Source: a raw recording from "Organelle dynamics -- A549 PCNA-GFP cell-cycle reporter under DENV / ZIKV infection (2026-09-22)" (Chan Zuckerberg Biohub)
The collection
Live A549 human lung adenocarcinoma cells with endogenously tagged PCNA-GFP, uninfected (well C2) or infected at MOI 5 with dengue virus (C3) or Zika virus (C4), 28 fields each, one well per condition. It was made to follow cell-cycle and organelle dynamics during infection. Cells were seeded at 70,000 per well and imaged in 3D on the mantis label-free and light-sheet microscope.
This movie: one Zika virus field, not chosen for what it shows, so it may be uneventful. Left: PCNA-GFP fluorescence (white), a reporter of DNA replication foci in S phase. Right: label-free phase of the same field, one plane. 91 frames, 30 min apart, from 3 h to 48 h after infection; virus was added before the first frame. 0.227 µm per pixel. No clock or scale bar is visible in the frames supplied. Limits: no channel reports which cells are infected. Fluorescence is a projection that may not span the cells' whole depth, reduced in size, at fixed contrast with gamma 0.55; the brightest parts can saturate. Bleaching, drift and focus are not corrected. Fields of one well can overlap and are not independent replicates.

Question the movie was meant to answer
How do PCNA signal and pattern, and cell number, shape and behaviour, change or stay the same from 3 h to 48 h after Zika virus addition, compared with the uninfected and dengue fields?

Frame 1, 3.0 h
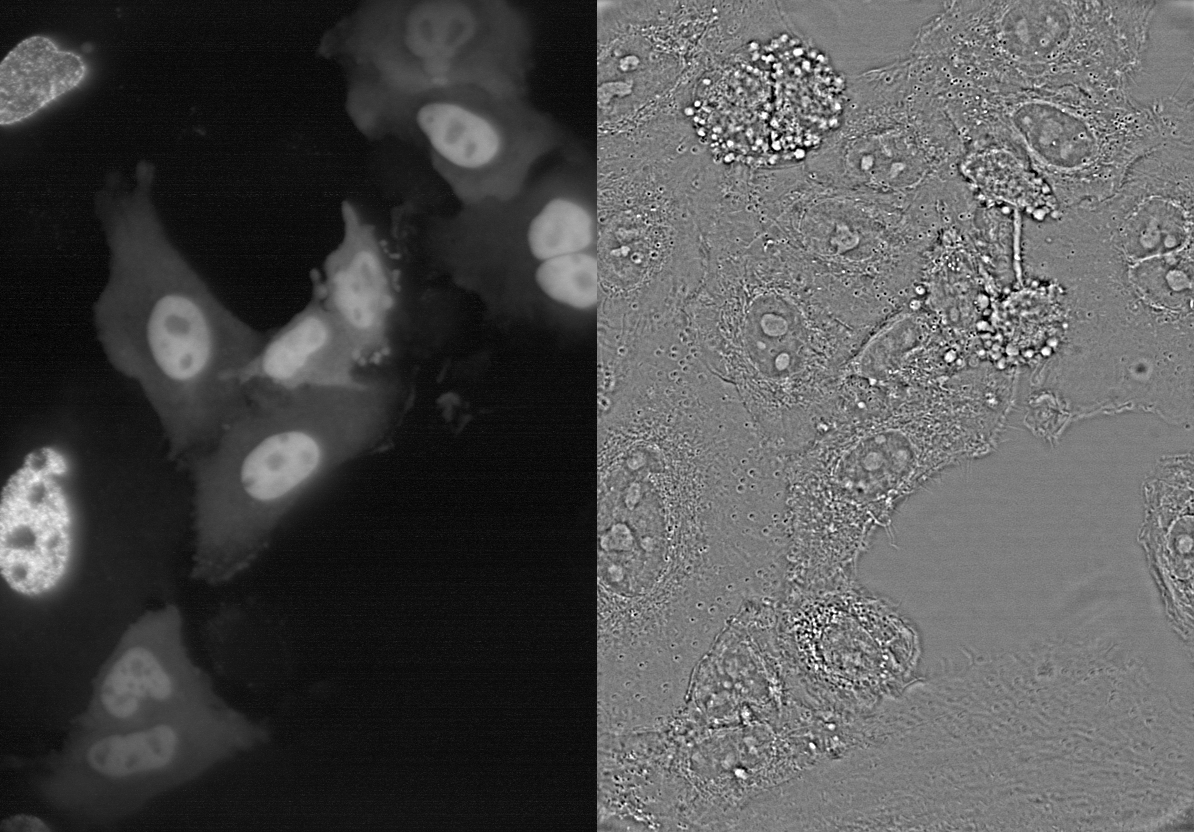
These A549 cells are an adherent lung epithelial carcinoma line whose cell cycle is read through PCNA, the sliding clamp that holds DNA polymerase on its template. PCNA is diffuse in the nucleus in G1 and G2, excluded from nucleoli, and gathers into foci where forks are active in S phase. Zika virus is an RNA virus that copies itself on ER membranes in the cytoplasm, so any effect on PCNA would be indirect, through cell-cycle control, stress or death.

At 3 h the population is asynchronous. Most labelled nuclei carry smooth PCNA with dark nucleoli, so they are outside S phase, though G1 and G2 cannot be told apart. The large nucleus at the left margin is brightly speckled, and the one above it has fine puncta and a bright rim, so both are probably replicating. Several spread cells seen in phase have little or no detectable PCNA-GFP, so tag expression is uneven and the reporter covers only part of the population.

Most cells are flat, with a cell-free gap beside them. A few are rounded and studded with vesicles or blebs, including two joined by a straight strand. These could be dividing or dying. At 3 h, extensive viral damage is unlikely, and no marker identifies infected cells.

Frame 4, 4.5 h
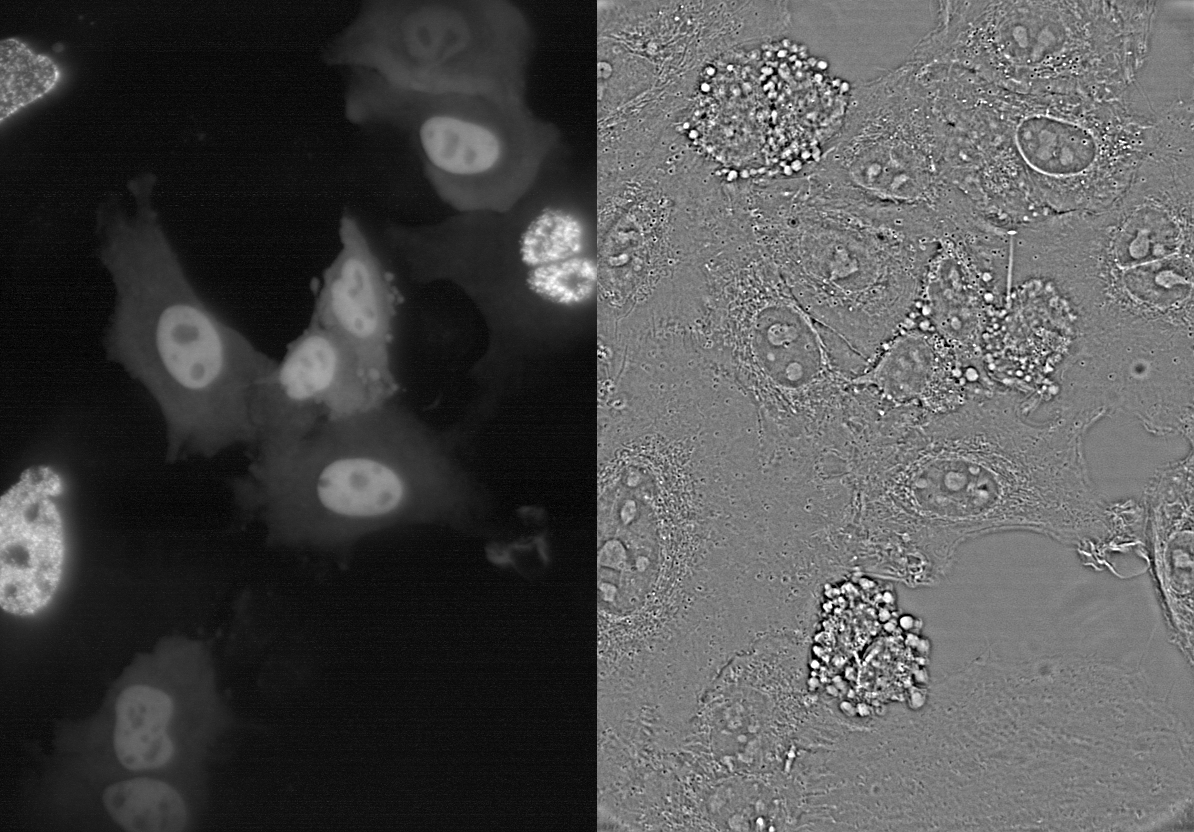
The cells are cycling normally, with replication starting and division finishing in the same field. In the paired nuclei at the right margin, PCNA is smooth until 3.5 h. It then gathers into bright foci in one nucleus by 4.0 h and in both by 4.5 h, so clamps are probably being loaded at newly fired origins. This near-synchrony suggests sister cells or one binucleate cell.

At the gap edge, a cell with barely detectable PCNA-GFP rounds into a smooth sphere by 3.5 h and is two blebbing halves by 4.0 h, which is mitosis and cytokinesis. The earlier pair joined by a strand now looks like daughters linked by an intercellular bridge rather than dying cells: one flattens by about 4.0 h while the strand persists.

The labelled cell near the gap crawls into it behind a ruffling lamella, retracting its tail between 4.0 and 4.5 h. Nothing here points to an effect of the virus.

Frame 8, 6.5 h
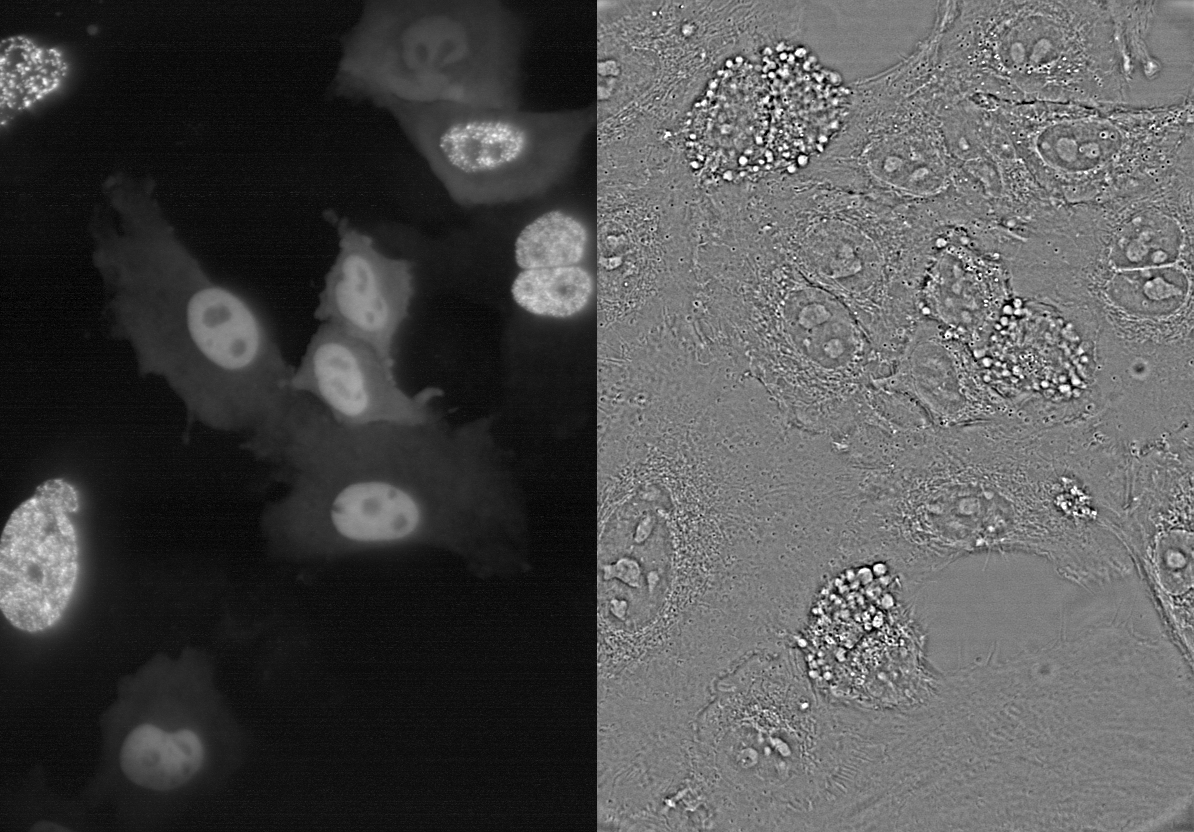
Another cell starts replicating DNA. Near the top right, the nucleus holds smooth PCNA until 6.0 h and is crowded with bright foci by 6.5 h, so clamps have loaded within about one frame interval. In the neighbouring pair, which started near 4 h, coarse foci become a denser, finer texture, probably as more origins fire. The nucleus in the top left corner goes the other way, from fine speckle to fewer, larger dots, which suggests later S phase.

The two small labelled cells in the centre keep smooth PCNA while the lower one loses blebs, flattens and gains a clear oval nucleus, as expected of a cell entering G1. The pair that divided at the gap edge is also starting to spread at its margin. The intercellular strand is gone by 5.0 h, by abscission or retraction.

The crawling cell broadens a thin protrusion into a lamella, and the small gap beside it closes. Cycling and motility continue with no visible sign of viral injury.

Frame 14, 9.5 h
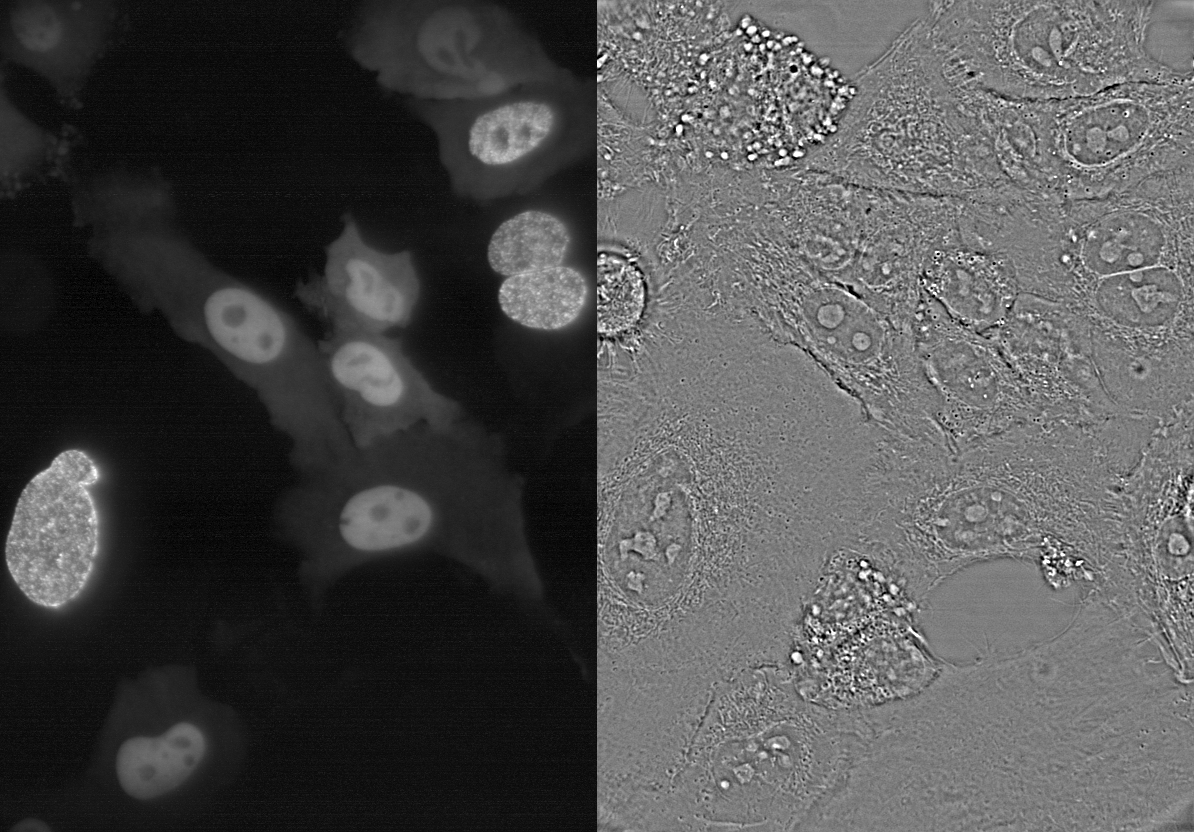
The cells move through the whole later cell cycle without a visible block. In the top-left corner, the nucleus has coarse PCNA foci at 7.0 h and smooth PCNA by 7.5 h, which supports the late S call: clamps are being unloaded as it enters G2. PCNA dims and spreads through a rounded cell by 8.5–9.0 h, as expected once the nuclear envelope breaks down, and two dim cells lie there at 9.5 h, probably its daughters. That G2 looks short, but the edge crops the cell.

A weakly labelled cell above the elongated labelled cell is flat at 8.0 h, two rounded halves at 8.5 h and flat again at 9.0 h. At the left edge, another has rounded up by 9.5 h on retraction fibres, probably in mitosis.

The right-hand pair, its upper neighbour and the large lobed nucleus remain in S phase. The lobed nucleus shifts from patchy to finer, more even foci with a bright rim, perhaps reflecting newly active replication domains. The central labelled nuclei stay smooth. Several blebbed cells flatten, favouring recovery after division over death.

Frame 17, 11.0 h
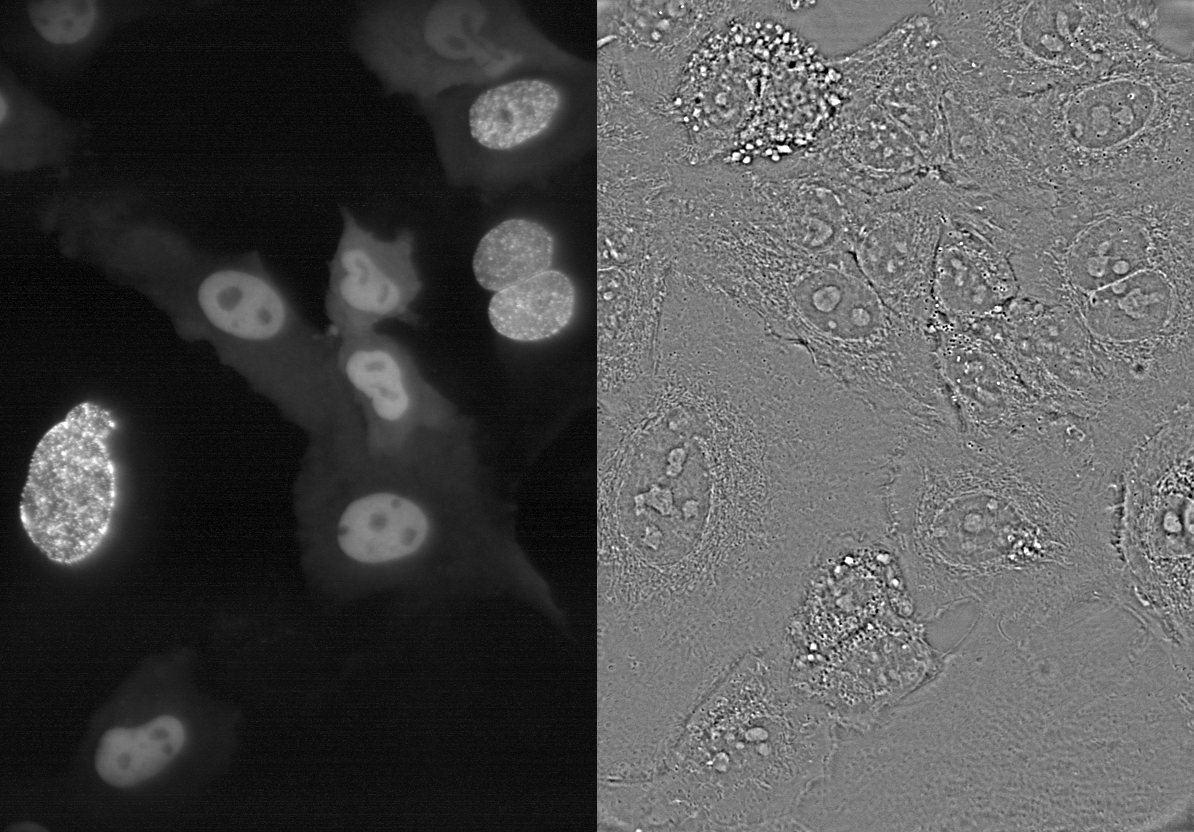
The population keeps replicating and dividing, still with no visible block. In the large lobed nucleus, PCNA foci grow coarser and brighter and concentrate along the nuclear rim. In HeLa cells, replication reaches the nuclear periphery after the early and nucleolar stages (PMC3447815), so this nucleus is probably in mid to late S, which has lasted at least 8 h. The right-hand pair and its upper neighbour also keep their foci, while the central nuclei stay smooth.

The rounded left-edge cell is blebbing at 10.0 h and flattens by 11.0 h, consistent with leaving mitosis. An unlabelled or weakly labelled cell beside the top blebbed cell appears as two rounded halves at 10.0 h and respreads by 10.5 h. The two dim top-left cells regain distinct nuclear PCNA, supporting their identity as daughters re-entering G1.

Cells spread over most of the small gap. The top blebbed body and the lower pair remain heavily vesiculated, so recovery is not universal; stress is possible, but no marker links it to Zika virus.

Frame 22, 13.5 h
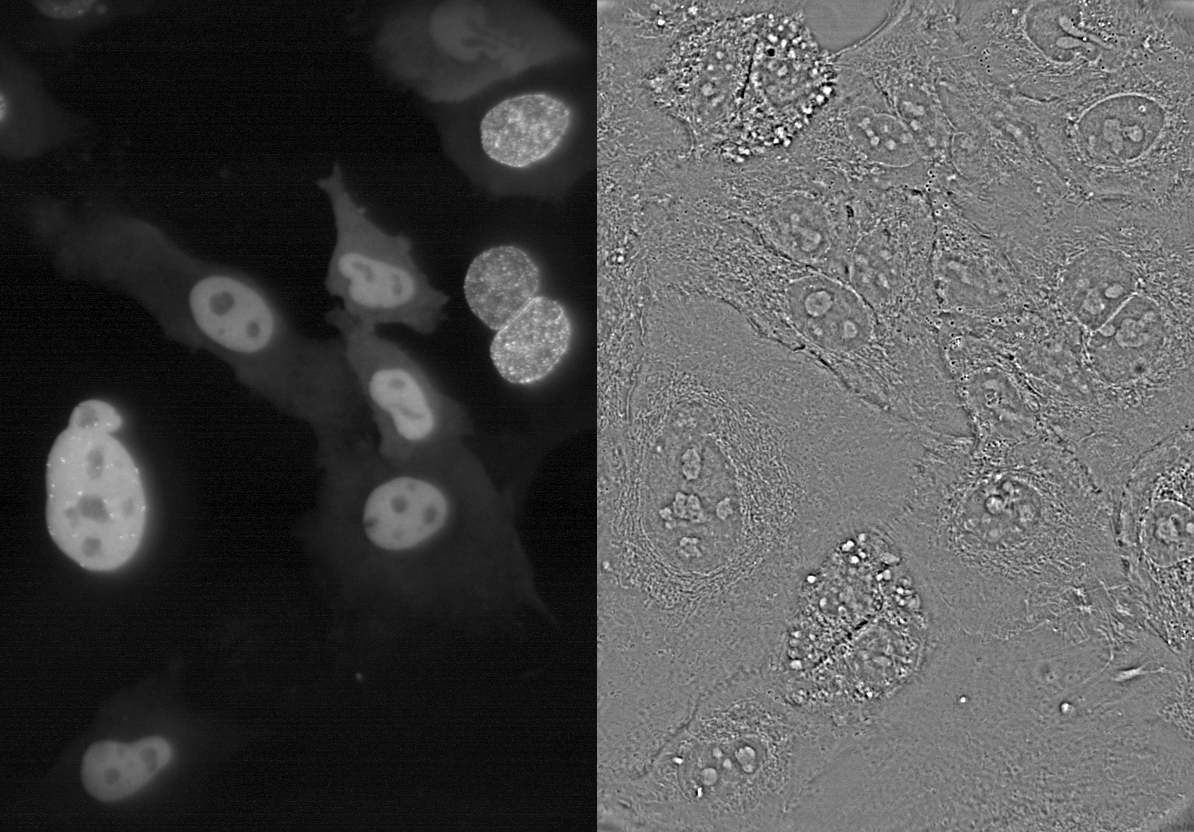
The large lobed nucleus finishes replicating its DNA. From 11.5 to 13.0 h its PCNA gathers into fewer, larger and brighter foci while the nucleoplasm between them darkens, a pattern that in other mammalian cells marks late-replicating heterochromatin. By 13.5 h PCNA is smooth, with dark nucleoli and a few residual puncta, so most clamps have been unloaded within about 30 min as the nucleus enters G2. The rim stage therefore came just before late S, and S phase lasted at least 10 h.

The right-hand pair keeps replicating, its foci brightening along the rims, probably as it enters mid S. The two cropped top-left nuclei look speckled by 13.5 h; if they are the daughters, they are starting S after a G1 of only about 4.5 h. The central nuclei stay smooth.

The top vesiculated body now resolves into two adjoining cells with nucleoli, and the lower pair also persists; neither has broken up. No Zika-related block is evident.

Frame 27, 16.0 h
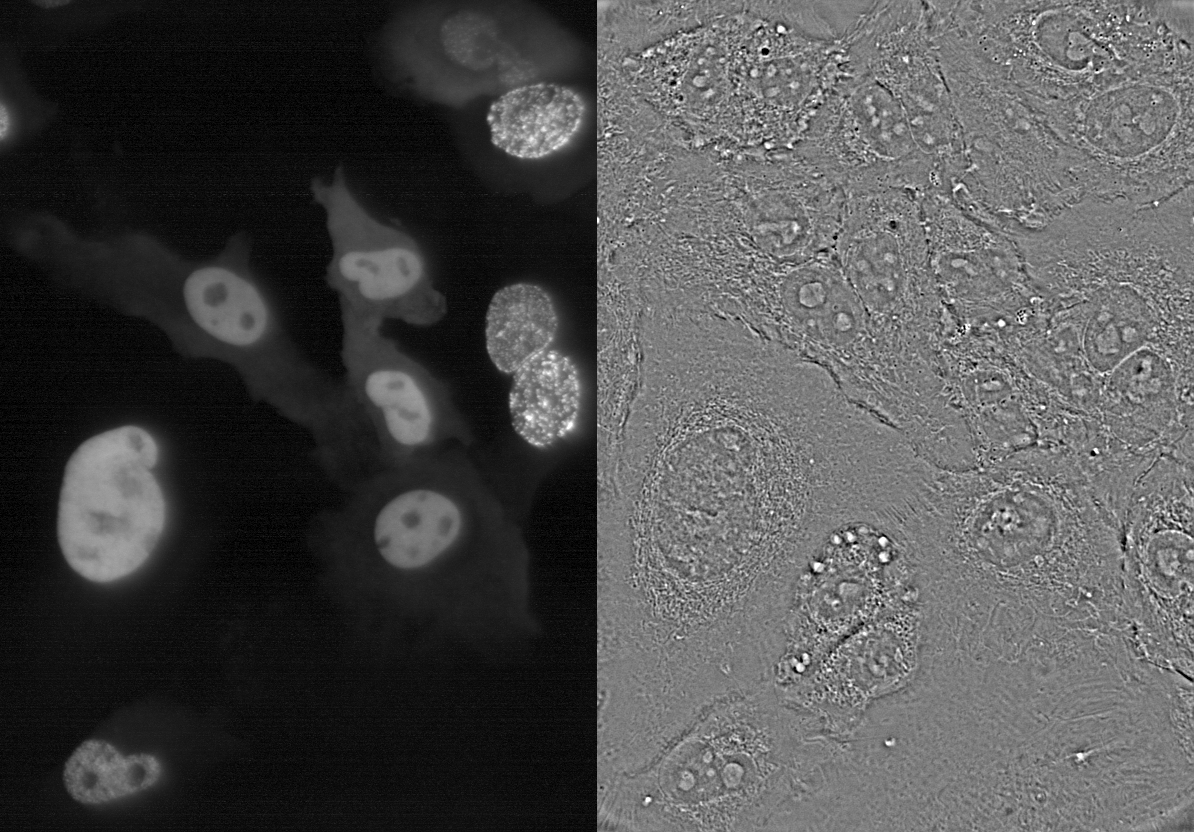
The large lobed nucleus completes G2 and appears to enter mitosis. Its last PCNA puncta go by about 15.0 h; by 16.0 h its nucleoli have faded in both channels and its interior is coarsely mottled in phase, as expected of prophase chromatin condensing. PCNA is still confined to the nucleus, so the envelope is probably intact. G2 thus lasted only about 2.5 h, with no sign of arrest.

Two more cells start S phase: the lower-left bilobed nucleus goes from smooth to speckled by 14.0 h, and the dim nucleus at the upper right by 16.0 h. Its brighter neighbour gains coarse rim foci, suggesting mid S.

The right-hand pair loses step: the lower nucleus gathers larger, brighter foci while the upper stays fine. This favours separate sister cells over one binucleate cell, whose nuclei usually share S-phase timing.

The top vesiculated cells flatten and shed their bright vesicles, as does the lower pair in part, weakening the earlier suggestion of stress.

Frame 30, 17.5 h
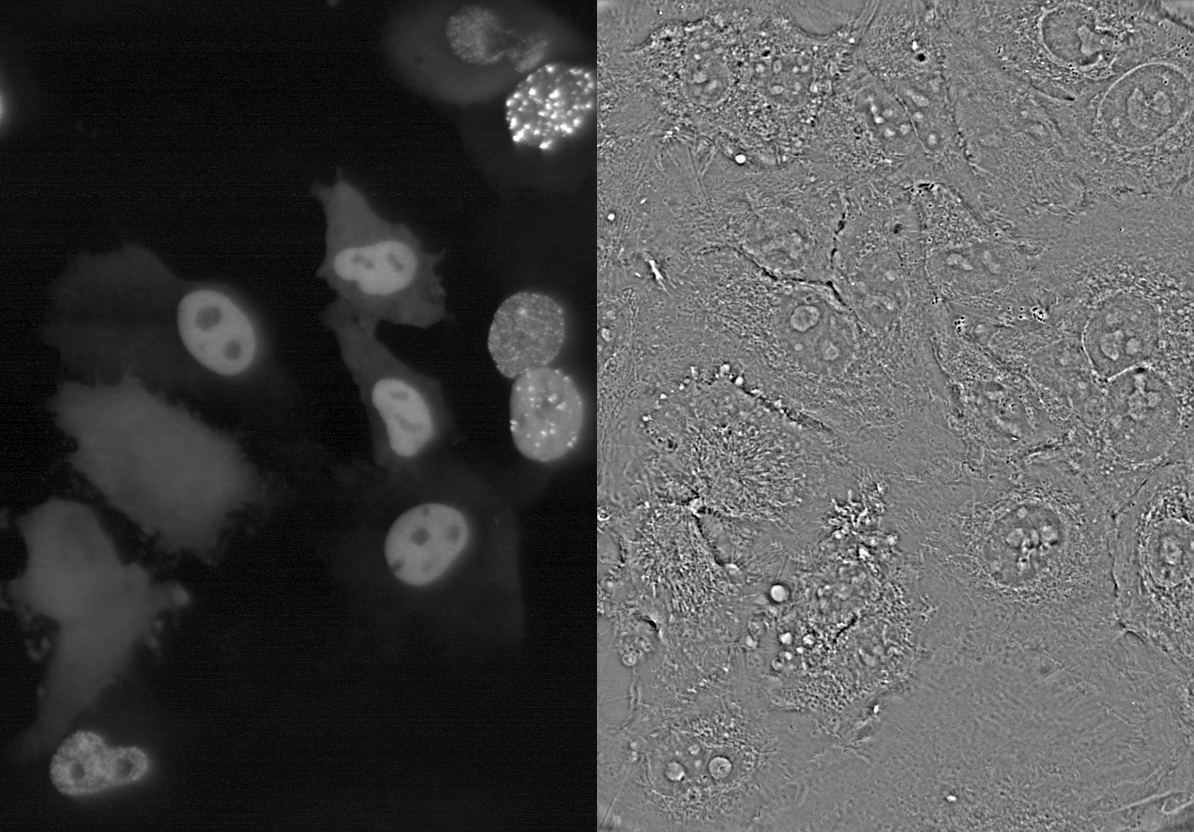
The large lobed cell divides, confirming the prophase call at 16.0 h. By 16.5 h its nuclear envelope has broken down: PCNA spreads through the cytoplasm and dims, mainly by dilution, while the cell retracts on a fringe of adhesion fibres. At 17.0 h it is rounded, and its chromosomes form a metaphase plate, a dark bar excluding PCNA. By 17.5 h two daughters lie on either side of that plate, already flattening with ragged, blebbing margins. The chromosomes therefore aligned and separated without a prolonged mitotic delay. PCNA is still diffuse in both daughters, so nuclear re-import is not yet evident.

The lower nucleus of the right-hand pair loses most foci as its nucleoplasm brightens, so most of its replication is done about 13 h after starting, although a few late sites remain; its partner stays finely speckled. The bright upper-right nucleus gathers large, discrete foci typical of late S.

The lower vesiculated pair regains vesicles by 17.5 h, so its recovery is incomplete and stress remains possible.

